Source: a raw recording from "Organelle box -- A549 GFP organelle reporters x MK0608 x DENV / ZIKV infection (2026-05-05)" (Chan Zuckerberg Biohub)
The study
Live human lung adenocarcinoma cells (A549), each well with one GFP organelle marker and one mCherry virus reporter, are filmed with or without dengue or Zika virus, and with the antiviral MK-0608 or its solvent DMSO.

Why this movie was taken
It is one of 15 fields filmed in this Zika-infected, DMSO-treated well; uninfected wells with DMSO or MK-0608 are the comparisons for this marker. Nobody chose it for its content. Top left: GFP-SEC61B (endoplasmic reticulum), maximum projection that may not span the whole cell depth. Top right: label-free phase, one plane. Bottom left: mCherry pAL17, a Zika translocation sensor; from general knowledge, not the record, such sensors are anchored in the endoplasmic reticulum and are built to enter the nucleus when the viral protease cuts them. Bottom right: merge, GFP green, mCherry magenta. Four frames, 0, 6, 12 and 18 h after the first; virus was added a few hours before filming, dose not given. 0.353 µm per pixel. Spinning-disk confocal; fixed contrast, gamma 0.7, brightest parts can saturate; no bleaching, drift or focus correction. Cells may move, divide or detach unseen between frames.

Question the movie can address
Do the endoplasmic reticulum marker, the sensor's location and the cells' appearance change over 18 h, and in which cells?

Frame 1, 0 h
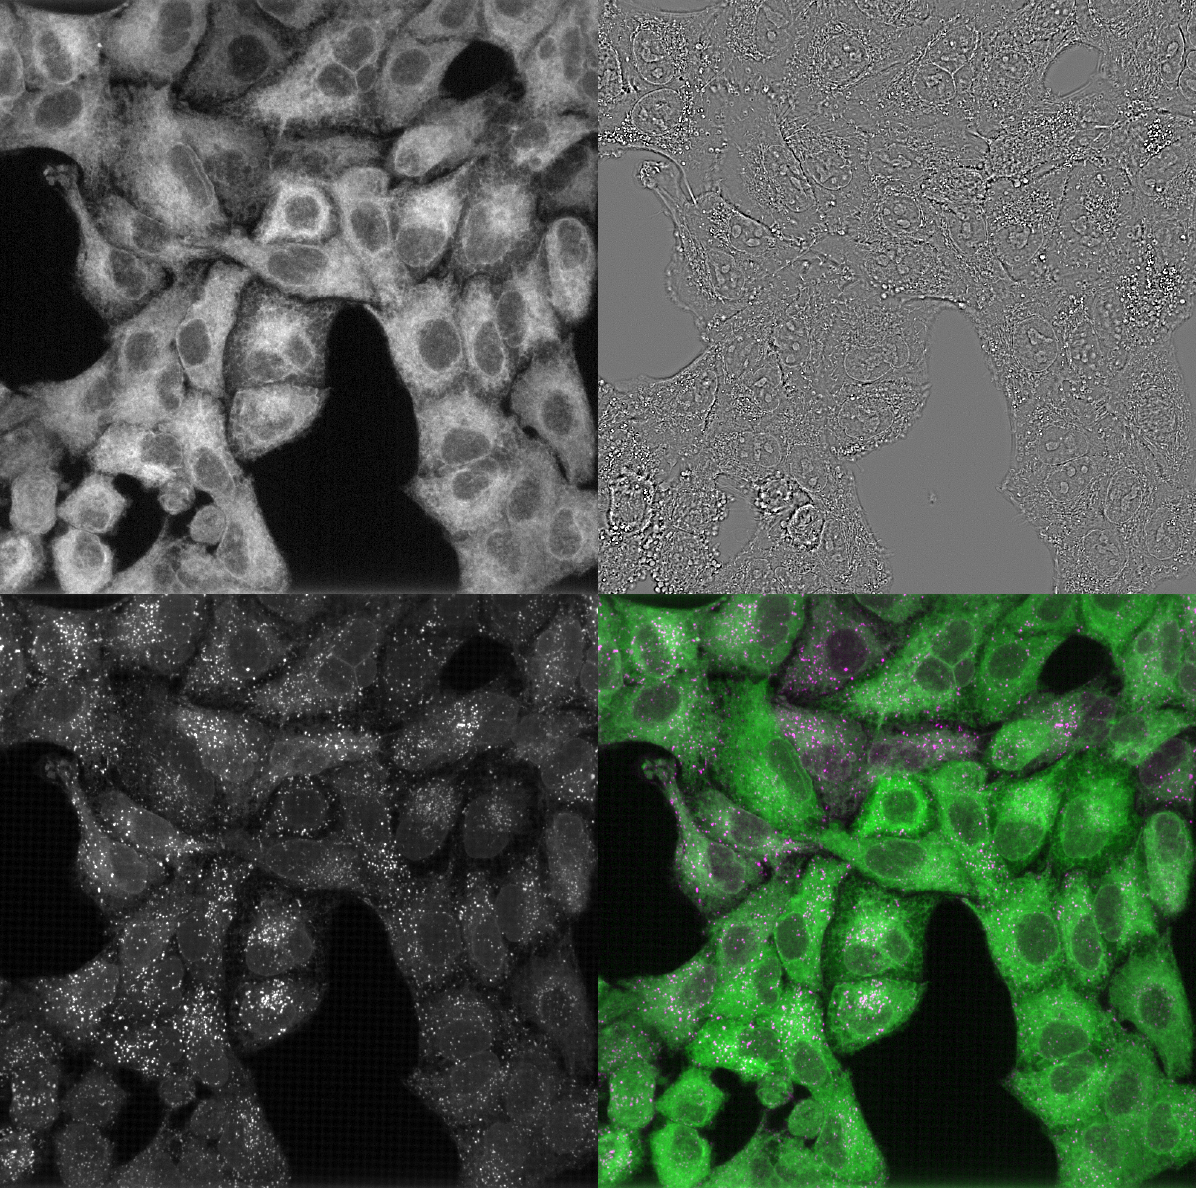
These A549 lung epithelial cells carry a map of their endoplasmic reticulum (ER) and a detector for Zika protease. SEC61B, part of the channel that feeds new proteins into the ER, outlines a cytoplasmic network continuous with the nuclear envelope. Zika is known to translate its polyprotein at this membrane and remodel it into replication compartments. Its NS2B-NS3 protease cuts the polyprotein on the cytosolic side, and should also cut the ER-anchored sensor, sending the mCherry part into the nucleus. DMSO leaves replication unblocked, so the film asks which cells show ER reorganisation, sensor release or injury.

At the start, most cells are spread in a sheet with open gaps, with intact nuclei and nucleoli in phase. Their ER fills the cytoplasm and rims dark nuclei. A few cells hold denser ER beside the nucleus, including a small central cell with a bright ring around it, but shape or thickness could explain that. SEC61B level also varies between neighbours, probably through unequal expression.

The sensor is mostly cytoplasmic puncta, perhaps aggregates or mCherry persisting in lysosomes. Many nuclei carry a faint haze, but none stands out strongly, so clear protease activity is not yet evident. Compact, rounded cells at the lower left may be dividing, stressed or loosely attached; infection cannot be assigned.

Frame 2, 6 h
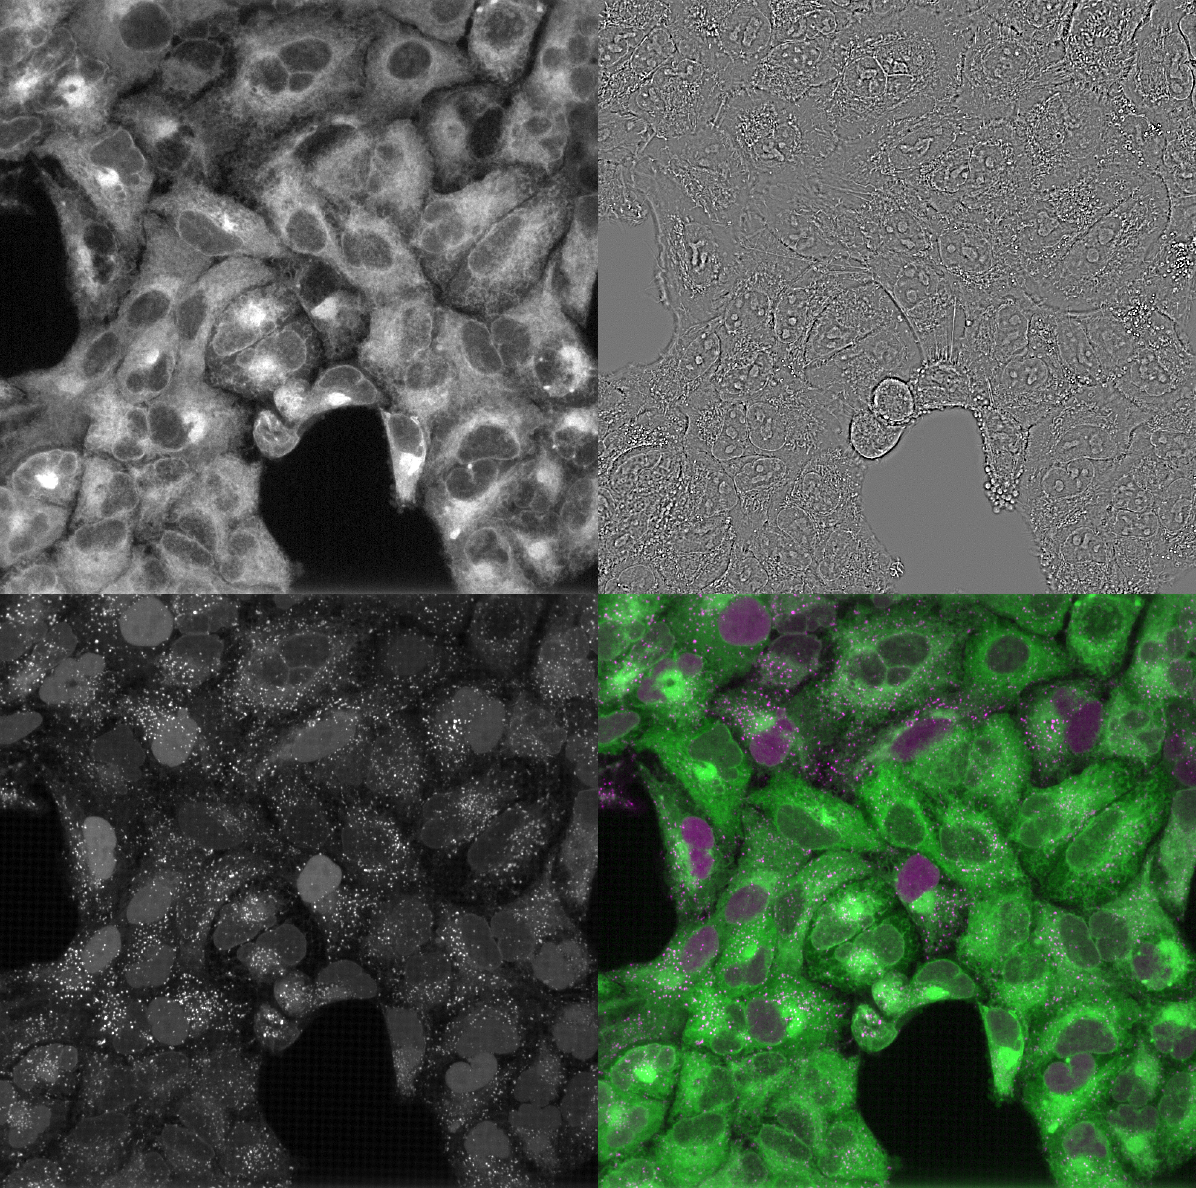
Zika protease has probably become active in a subset of cells. Their nuclei now fill with sensor mCherry, which none did strongly at 0 h, as expected if NS2B-NS3 cuts the anchor and frees the fragment for import. Neighbours with nuclei still dark or hazy suggest that infection is uneven or out of step, though sensor level may differ too.

The ER is also reorganising: SEC61B gathers into dense patches beside the nucleus, some nestled against indented or lobed nuclei. Zika is known to collect ER membranes around its replication sites, so these are plausible replication zones, though SEC61B alone cannot show viral RNA. Several sensor-positive cells have such a patch, including one near the centre, but others have a patch with only weak nuclear signal, so the two changes are not strictly coupled.

Most sensor-positive cells remain spread, so protease activity apparently precedes overt injury. At the lower gap, two cells are rounded and another is narrow and blebbed, perhaps from stress; the rounded pair could also be dividing.

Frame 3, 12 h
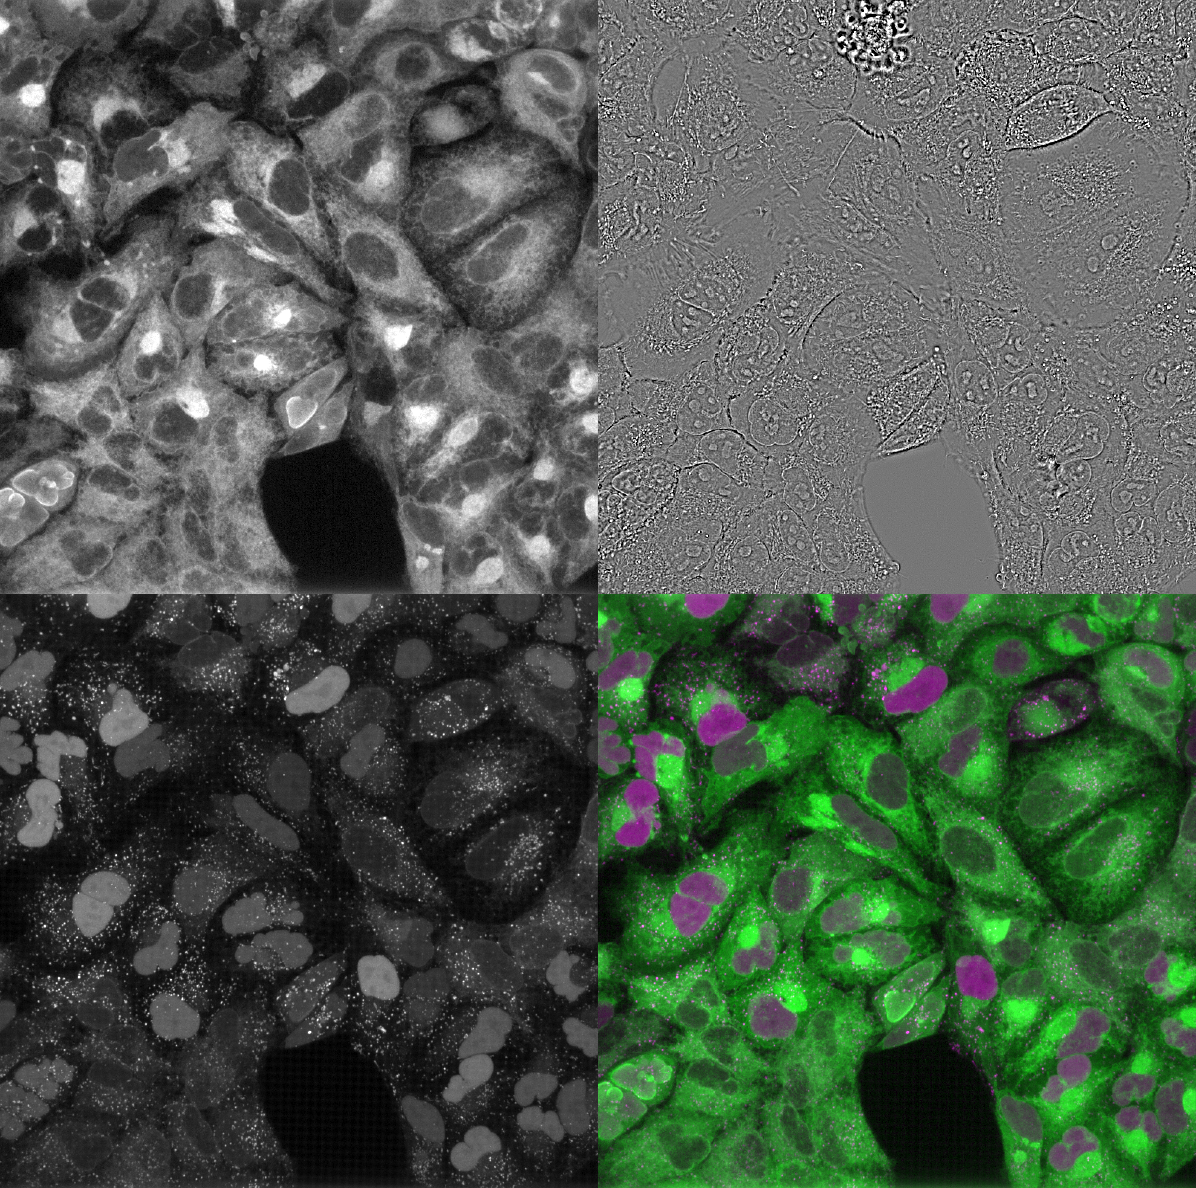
Zika infection appears to be advancing through much of the sheet: more nuclei now hold sensor mCherry, and several are brighter than any at 6 h. Protease cleavage followed by accumulation in the nucleus would explain this. Cytoplasmic sensor puncta have faded by about 30% since 0 h, more than in uninfected wells, which fits release but could include reduced synthesis.

In many of these cells the ER has condensed from loose patches into compact, SEC61B-dense bodies lodged in the hollows of bent or lobed nuclei. In A549 cells, Zika is known to gather replication sites and modified ER beside the nucleus inside a vimentin cage (PMC13288479). Such a factory may press on the nucleus, but some uninfected cells also have lobed nuclei, with looser ER between the lobes. The adjoining central pair had ER patches but only weak nuclear sensor at 6 h; now both have clear nuclear signal, so ER gathering can precede detectable release.

The two large cells at the right keep reticular ER and dim nuclei, as do many at the lower left, perhaps uninfected or delayed. A pair at the lower-left edge differs, with sharply outlined ER membranes and moderate nuclear sensor. Two contracted, angular cells now sit where the rounded pair was, beside a cell with a very bright sensor nucleus; whether they are that pair is unknown, so division remains unproven. A blebbed clump at the top suggests death, but its infection status is unclear.

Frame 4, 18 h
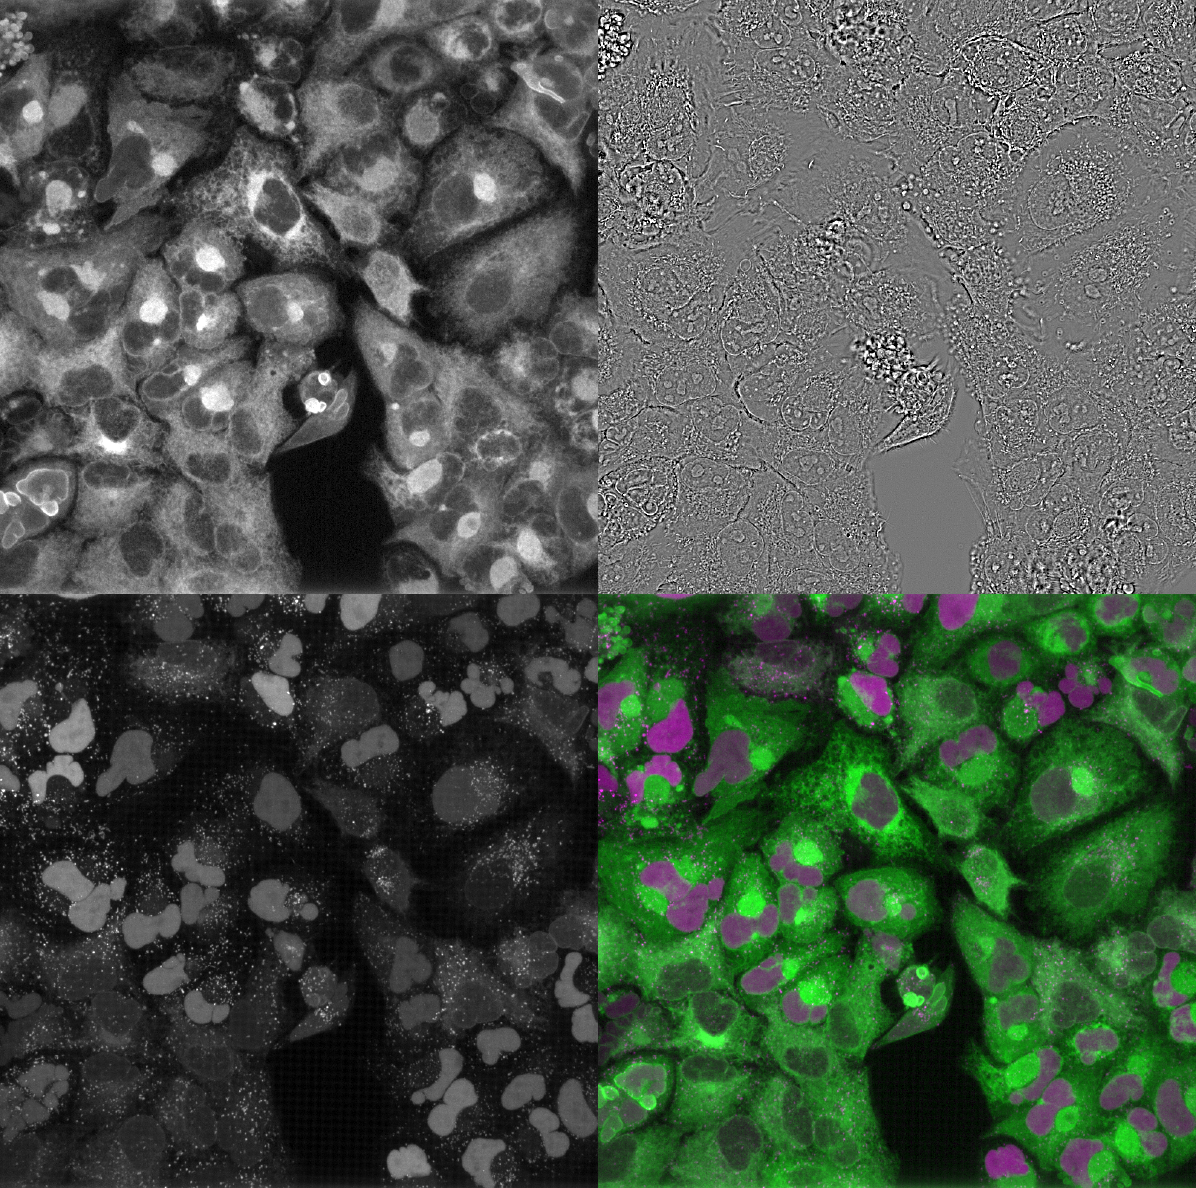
Zika infection appears to keep spreading or emerging late, and cells that responded earlier are becoming more distorted. The upper of the two large cells at the right, reticular at 12 h, now has a compact SEC61B-dense body beside its nucleus and about twice the nuclear sensor signal. Its lower neighbour remains reticular and dim, as do many cells at the lower left, which argues against a sheet-wide drift in signal. Sensor puncta continue to fade, to roughly 40% below 0 h.

Where ER bodies are established, many nuclei are now deeply lobed or appear split around them, most clearly in the left-centre cells. Pressure from the growing factory and its cytoskeleton could do this, but lobed nuclei also occur in uninfected wells, so the compact ER body and bright sensor are the better signs of infection. The most broken-up nuclei, toward the upper right, still hold bright sensor and might be apoptotic or extremely lobed.

Injury is also clearer. Beside the gap, one of the two angular cells has apparently rounded up, with spherical SEC61B-bright bodies and only moderate sensor signal, while its partner stays narrow. A separate granular, blebbed clump adjoins them over a small sensor-containing body, perhaps a shrunken nucleus. The gap now extends up between neighbours through the place of the very bright sensor cell seen at 12 h. That cell may have moved, shrunk into the clump or detached, so loss of a sensor-positive cell is possible but not shown.

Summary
SEC61B marks the ER, where Zika is known to make its polyprotein and build replication compartments. Cleavage of the ER-anchored sensor by NS2B-NS3 should send mCherry into the nucleus. At 0 h most cells had reticular ER, cytoplasmic sensor puncta and, at most, hazy nuclei. By 6 h a subset had clear nuclear sensor, and SEC61B patches had formed beside nuclei, not always in the same cells. By 12 h both changes were more widespread, and many patches had become compact bodies seated in nuclear hollows. By 18 h more cells had joined, including one of the two large right-hand cells, and many nuclei were deeply lobed around these bodies. Sensor puncta faded by about 40% over the film. This probably reflects Zika replication starting at different times, through uneven initial infection, later spread or both. Most sensor-positive cells stayed attached. At 18 h a blebbed clump and a rounded cell with SEC61B-bright spheres lay beside the gap, and a cell there with a very bright sensor nucleus at 12 h was no longer in place.

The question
Mostly answered for the ER and the sensor. Both change in a growing subset of cells: nuclear sensor is clear at 6 h and stronger and commoner at 12 and 18 h, and SEC61B patches become compact bodies, often in sensor-positive cells. Many lower-left cells and the lower large right-hand cell keep reticular ER and dim nuclei, which argues against a uniform imaging drift. In five fields from the uninfected DMSO and MK-0608 wells, no comparably bright sensor nuclei developed, the densest ER signal waned and puncta faded only 3-15%; a second field of this Zika well repeated the changes. This supports attribution to infection, though each condition here is one well and viral staining is absent. Appearance is less specific: lobed nuclei, rounded cells and blebbed clumps also occur without virus. Six-hour gaps prevent reliable tracking of most cells, and the causes of death are unresolved.

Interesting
1. The adjoining central pair had ER patches at 6 h but clear nuclear sensor only at 12 h. ER gathering may precede detectable cleavage, or the sensor may respond slowly. Moderate confidence; filming every 15 minutes, with staining for NS3 and double-stranded RNA, would test this.

2. Many nuclei curve or lobe around the ER bodies, so a stiff factory may be pressing on them; in A549 cells Zika-modified ER gathers inside a vimentin cage (PMC13288479). The association is fairly secure, the force is a guess: some uninfected cells also have strongly lobed nuclei around looser ER. Comparing nuclear shape between infected and uninfected wells, then tracking lamin and microtubules with microtubule disruption after ER bodies form, would test it.

3. Some cells have sharply outlined, SEC61B-bright membranes: the pair beside the gap at 12 h, with only modest sensor signal, and a lower-left edge pair and an upper-right cell with clear nuclear sensor. The feature therefore does not track sensor release simply. One of the gap pair apparently rounded up by 18 h. This could be late infection, ER stress or early death. Low confidence; viral-antigen, caspase and membrane-integrity markers, with its frequency counted in uninfected wells, would separate them.

